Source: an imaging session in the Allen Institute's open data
# A small eye movement can switch somatostatin neurons on and off

For more than half an hour, one inhibitory neuron in a mouse's primary visual cortex ignored a certain photograph, through 393 presentations. Then the mouse began to run, and that photograph started to evoke some of the cell's largest responses. It looked as though running had changed what the cell prefers. The better explanation lies in the eye. The running mouse looked a few degrees further to one side, and whenever its eye flicked back the cell fell silent again, although the animal kept running and the picture stayed the same.

The neuron was one of four somatostatin (Sst) cells recorded together. These cells are often described as broad poolers of nearby activity. Here three of the four were sparse and particular. They responded strongly when a suitable picture met a suitable eye position, and more strongly still when that picture repeated and the mouse was aroused or running. Four cells in one mouse show what Sst cells can do, but not how common it is.

## The circuit and the experiment

Sst cells are one of the main classes of cortical inhibitory neuron. Many of them inhibit the dendrites of pyramidal cells, the excitatory majority, and so regulate how those cells combine their inputs. They are inhibited in turn by VIP interneurons, which are active during arousal. The synapses from pyramidal cells onto Martinotti cells, the best-known Sst type, strengthen during a train of spikes. In layer 5 of rat slices, brief bursts in just four pyramidal cells can recruit this inhibition across a whole neighbourhood (Berger et al., 2010, PLoS Biology).

The four cells, called A to D, lay 275 µm deep, around the lower part of layer 2/3, and 90 to 340 µm apart; dimmer neighbours went unmeasured. They were imaged 31 times a second with the calcium indicator GCaMP6f in a five-month-old, head-fixed male. One of eight natural pictures flashed for 250 ms every 750 ms. After a series of repeats, typically 12, the picture changed, and licking at the change earned water. About 4% of flashes were omitted. The mouse had trained on other pictures, and this was only its second session with these. Five minutes of grey screen came before and after the hour-long task, and ten showings of a 30-second film ended the session.

The mouse divided the hour into three states. For about 15 minutes it sat still and worked, reporting 43 of 53 changes. For the next 19 it sat idle, reporting 1 of 115. Then it ran almost without pause at about 19 cm/s, with its pupil nearly doubled in diameter, and reported 4 of 156.

All four cells began to respond 70 to 90 ms after a flash appeared, and their calcium peaked at about 300 ms. A response below means the rise in fluorescence as a percentage of the cell's resting brightness above the surrounding tissue, allowing for the tail of the previous flash. A cell's preferred pictures are the two to five that drove it best. Eye position is horizontal, with zero at its usual place in the sitting mouse. The degrees rest on an assumed eye geometry, and true angles could be up to about twice as large.

## Eye position decides which picture a cell prefers

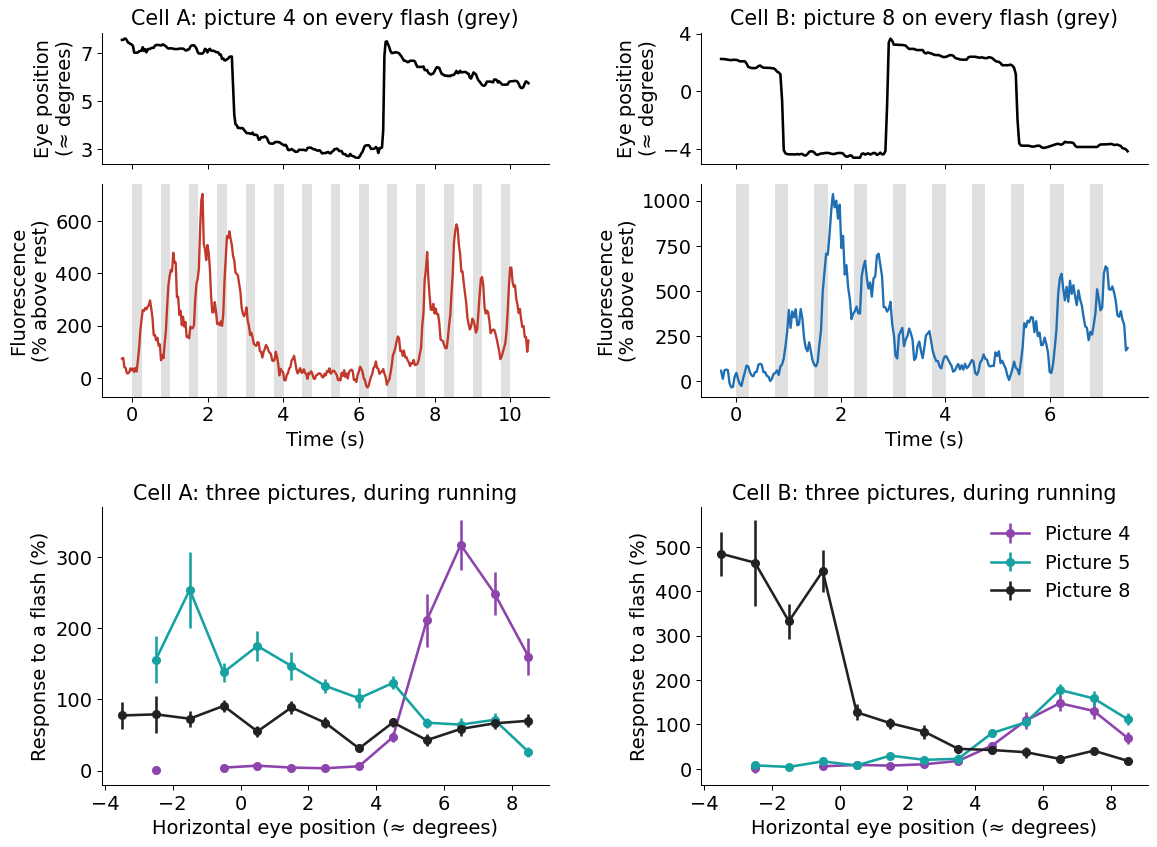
The upper panels show two chosen examples in which the picture stays the same while saccades, rapid jumps of the eye, turn a cell off and on. The lower panels average across the running period, with standard errors.

During running, cell A answered picture 4 with a mean response of 234% when the eye was beyond +5°, and 5% when it was short of +4°. Running speed was nearly identical in the two cases (16 and 17 cm/s), as was pupil size. Most of the rise occurred across about 2°. In all nine series in which the eye visited both zones, the cell responded more in the favourable one. Cells B and C switched on with it, from 13% to 124% and from 5% to 110%. While the mouse sat, its eye had never reached that zone during this picture, so whether running was also needed is unknown.

Cell B reversed its preference outright. With the eye on the negative side, it gave 447% to picture 8 and 14% to picture 5. With the eye beyond +5°, it gave 29% to picture 8 and 132% to picture 5. Cell C responded to picture 8 at both ends of the eye's range and weakly in between. Cell D depended least on the eye.

In held-out series during running, picture identity alone predicted 30%, 13%, 17% and 41% of the flash-to-flash variance in cells A to D. Picture and eye position together predicted 58%, 61%, 29% and 46%. Every cell beat all 100 controls in which the eye record was shifted in time. Speed and pupil size, which barely varied in this period, added at most one percentage point to the picture alone, and brain motion at most six. In cell A's switch, the response of the surrounding tissue was only about a twentieth of the cell's own.

The cells were not simply signalling eye position or movement. Eye position helped only when each picture was allowed its own dependence on it, and 77 saccades across a grey screen changed fluorescence by just 3 to 7% on average.

The probable mechanism is ordinary vision: a saccade slides a different part of the picture over the cell's receptive field. The surprise is the steepness. A cell averaging many differently tuned inputs over a wide area should tolerate a small shift. Because three cells up to 340 µm apart switched together for picture 4, that edge probably arises in input they share. My guess is that overlapping groups of similarly tuned pyramidal cells drive them, with facilitating synapses and a firing threshold sharpening the edge. The indicator, which under-reports weak firing, probably sharpens it further. Receptive fields were not mapped, so the responsible picture features are unknown.

## Three cells respond in rare bouts, and the fourth responds often

Cells A, B and C each gave a large response, above 100%, to only 7 to 8% of the 4,629 flashes. The strongest tenth of flashes supplied 53 to 58% of their summed response. One picture drew a single large response from the three cells together in 535 presentations. Cell D gave large responses to 33% of flashes and was well driven by five of the eight pictures.

Large responses came in bouts. After one, the next flash of the same picture evoked another 70%, 69% and 51% of the time in cells A, B and C. Shuffling flashes within each picture and behavioural state gave only 30%, 35% and 18%. A steady eye, holding an effective feature in place for several seconds, is probably a large part of the reason.

Cells A to C also favoured similar pictures, with correlations of 0.52 to 0.79 between their preferences, while D stood apart (−0.40 to 0.05). Once picture, eye position, state and repetition were accounted for, the cells shared only modest fluctuations: 0.31 for the closest pair and 0.10 to 0.16 for the others. Cell D may belong to a different Sst subtype or be wired to different pyramidal cells. This mouse line also labels a small minority of fast-spiking interneurons (Hu et al., 2013, Frontiers in Neural Circuits), so its identity is open.

## Responses double during running, perhaps through arousal

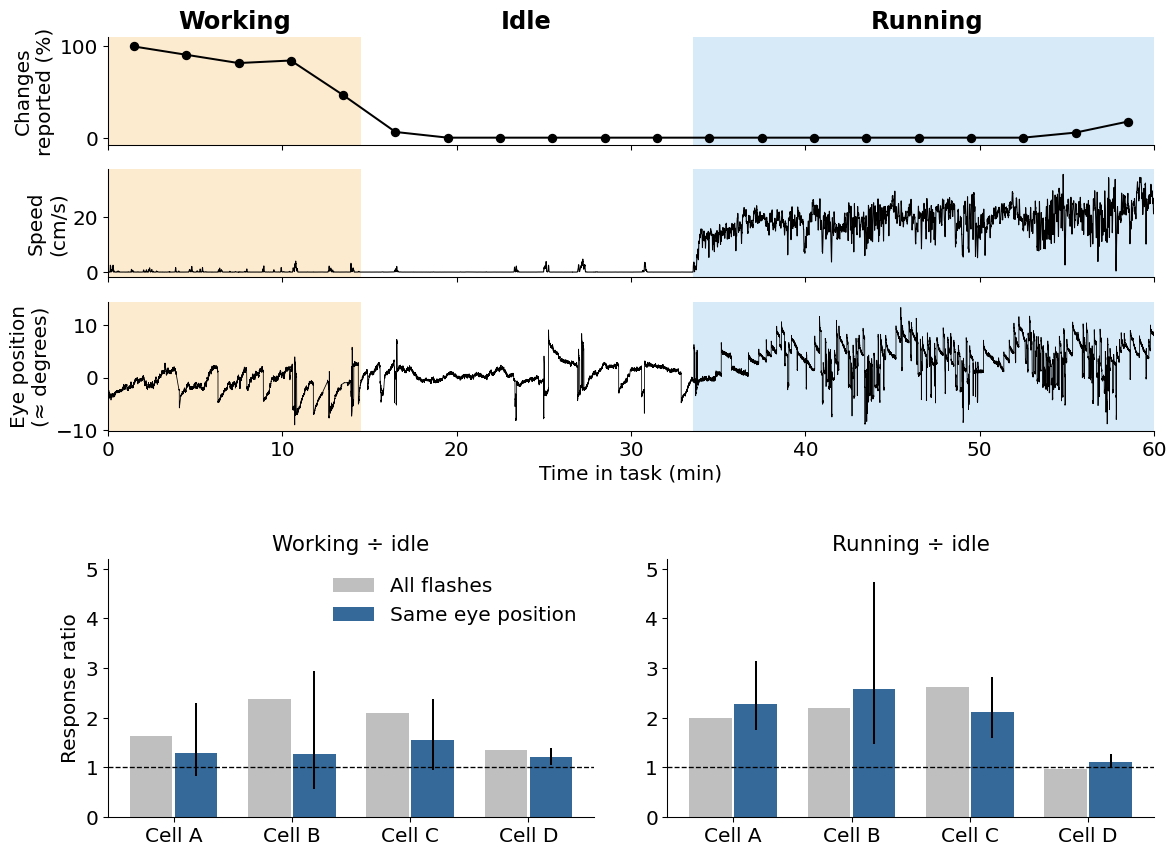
The eye moved differently in each state. Its median position was about −1° during work, +1° during idleness and +4° during running. Saccades, typically 6° in size, rose from about 1.4 a minute in the sitting mouse to 10 a minute in the running one. Each state therefore gave the retina somewhat different pictures.

This matters for the comparison of work with idleness. Taken at face value, cells A, B and C responded to their preferred pictures 1.6, 2.4 and 2.1 times as strongly while the mouse worked. At matching eye positions, the ratios fell to 1.3, 1.3 and 1.6, and each 95% interval, shown on the bars, included no difference. An effect of engagement remains possible, but these three cells do not establish one. Cell D kept a small advantage of 1.2.

The increase during running survived the same test. At matching eye positions, cells A, B and C responded 2.3, 2.6 and 2.1 times as strongly as during idleness, with all intervals well above one. Cell D changed little (1.1), but it dimmed by almost 90% over the hour, probably as the focus drifted, so its comparisons between states are unreliable. The others dimmed by a quarter to a third between idleness and running, yet their responses grew 1.4 to 1.9 times in absolute brightness too.

Much of this gain may not need running. While the mouse sat still, cell A responded 2.1 times as strongly (95% interval 1.5 to 3.2) when the pupil was in its widest third as in its narrowest, again at matching eye positions. Cells B and C leaned the same way, at 2.0 and 1.5, with less certainty. Faster running added nothing to slower running. Compared with the working mouse, the running one had responses 1.9 times as large in A and B, and no larger in C.

Nor did every response rise. Cell C answered picture 3 with 52% during idleness and only 5% during running, at similar eye positions. State may therefore alter selectivity as well as gain, though this is a single case noticed after the fact.

The overall increase goes against the simplest circuit account, in which running excites VIP cells and they silence Sst cells. It agrees with Dipoppa et al. (2018, Neuron), who found that locomotion increases Sst responses to large stimuli. Stronger excitation from the visual pathway probably outweighs any added inhibition. Because the mouse ran in one long bout, running cannot be fully separated here from arousal, the extra light through a wider pupil or the passage of time.

## Responses grow as a preferred picture repeats

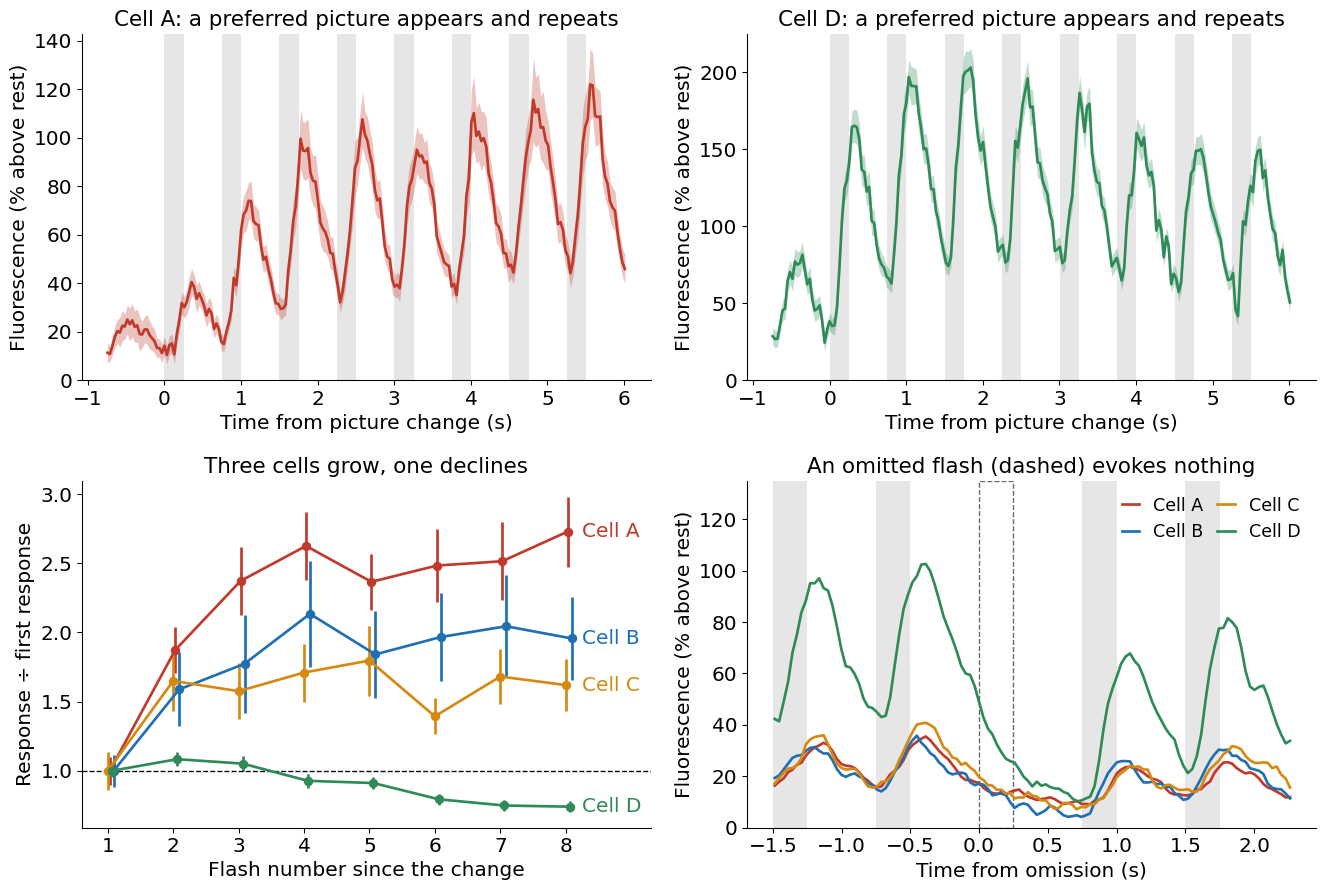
The change of picture is the event that earns water, yet cells A to C answered a preferred picture least when it first appeared. Flashes four to eight evoked 2.5 times the first response in cell A (95% interval 2.1 to 3.0), 2.0 times in B (1.4 to 2.7) and 1.6 times in C (1.2 to 2.3). Cell A grew in 89% of 83 series and levelled off by the fourth flash, a little over two seconds after the change. Cell D did the opposite, falling to 0.82 of its first response.

The other pictures, taken together, produced no growth in A to C (0.8 to 0.9), so across all eight the ratios were only 1.6, 1.2 and 1.2. For preferred pictures, growth in A and C persisted when the eye was steady and the mouse had stopped working, so it needs neither saccades nor reward. It was less secure in B, where it appeared for only one of two preferred pictures and was not significant under those stricter conditions. Simple piling up of calcium does not explain it: measuring each rise from the level just before the flash still gave ratios of 1.5 to 2.3.

Growth also appeared without any change on the screen. On seven occasions a saccade brought picture 8 into cell B's favourable zone and the eye stayed there. Each time, the next two flashes evoked more on average than the first, 496% against 316%. These are few events, but they suggest that the build-up starts when a cell's own input begins.

Even the declining cell showed carry-over from recent activity. Cell D's first response to a preferred picture was 163% if the previous picture had also been a preferred one, and 100% otherwise. Its decline over repeats appeared only in the first case.

Facilitating synapses from pyramidal cells are a natural candidate for the growth, although it would have to last across half-second gaps. Waning inhibition from VIP cells is another, and the indicator's nonlinearity may contribute. Both directions of adaptation are known: with sustained high-contrast stimuli, 32% of Sst cells sensitized and 68% depressed (Heintz et al., 2022, Nature Communications). If the growth reflects firing, the targets of cells A to C receive least inhibition from them when a feature first arrives and more once it persists. That would help new input stand out, but no target cell was recorded.

## A missing flash evokes nothing

Across 178 omissions, all four cells simply decayed towards rest, as the last panel above shows. None responded at the expected time or ramped up towards the next flash. This differs from VIP cells, which ramp up during omissions of familiar pictures in the same task (Garrett et al., 2020, eLife).

The longer pause gave no clear recovery either. The next response was 0.73, 1.07, 0.56 and 0.77 of the preceding one in cells A to D, though only cell C's drop held up however the calcium tail was treated. Cell C fell back to about its first-flash level. Cell A still gave 2.2 times its first-flash response to preferred pictures, so much of its build-up outlasted 1.25 seconds of grey screen, during which most of its calcium signal had decayed. Either fading facilitation or lingering VIP inhibition could produce the drop in C.

## A film can hold the cells on for twenty seconds

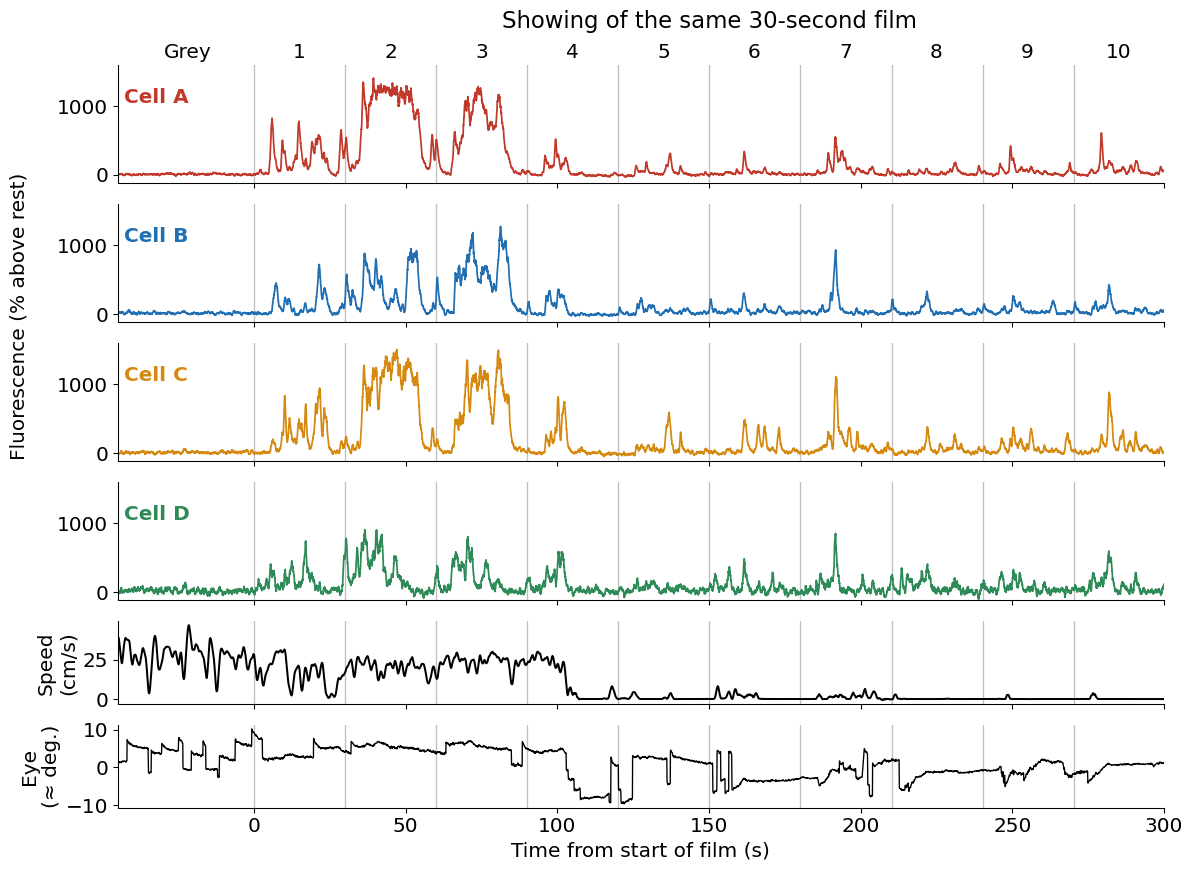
Running alone hardly activated these cells. During five minutes of grey screen, with the mouse running at 25 cm/s, none spent more than about 1% of the time above twice its resting brightness. During the first three showings of the film, with the mouse still running, they spent 55 to 76% of the time there.

On the second and third showings, cells A and C stayed more than 300% above rest for 18 to 20 seconds without a break, averaging roughly 800 to 1,100%. This was their strongest activity of the session. Both plateaus began 5 to 6 seconds into the film and ended near its 24th or 25th second, which ties them to the film's content. The surrounding tissue brightened by less than a twentieth as much.

The mouse stopped during the fourth showing, and its eye shifted and its pupil narrowed. Over the last six, mean activity was about a tenth of that in the first three for cell A, a sixth for B and C, and a third for D. The cells still followed the film, with average correlations of 0.41 to 0.57 between showings, against at most 0.23 for time-shifted controls.

The two plateau showings were the only ones in which the mouse ran without a pause, but speed alone did not set the response. Over the same early stretch of film, the mouse ran about equally fast on all of the first four showings, yet cell A averaged about 250%, 1,100%, 680% and 190%. The eye sat near +6° on the two strong showings and at +3° to +4° on the weak ones. My guess is that the plateaus arose when a favourable eye position, running and uninterrupted input coincided. Two episodes cannot prove this, and habituation to the film may also have contributed to the later fall.

## One cell responds more just before a mistaken lick

While working, the mouse sometimes licked at a picture that had not changed. On 65 such flashes, cell D's early response was about 16 percentage points larger than on other flashes in the same series, against a mean of 54%. This is an exploratory result, with p between about 0.001 and 0.02 depending on how the calcium tail is treated. The difference was present 130 to 290 ms after the picture appeared, before any of these licks reached the spout. It was absent one flash earlier, and cells A to C showed no reliable equivalent.

Cell D is the one cell whose response to preferred pictures is larger early in a series. A chance surge in the pyramidal cells that feed it might therefore resemble a real change and prompt a lick. Preparation to move could equally have raised the response. No cell distinguished 44 detected changes from 17 missed ones around the working period, but that sample is too small to reveal a difference of this size in cell D.

## What this says about the circuit

In this patch of cortex, Sst activity depended first on what fell on the retina, and then on how long it had been there and whether the animal was aroused or running. A shift of the eye could recruit three cells together, as with picture 4, or favour one over another, as with picture 5 in cells A and B. Saccades therefore probably change both the amount of dendritic inhibition and which cells supply it.

Other work shows that Sst cells become more active as a stimulus grows familiar over days (Hayden et al., 2021, Journal of Neuroscience). The sparseness of cells A to C could partly reflect pictures that were only one session old, which a single recording cannot test. What it does show is that an Sst cell that appears silent, unreliable or newly tuned may be responding faithfully to a picture that the eye has moved by a few degrees.

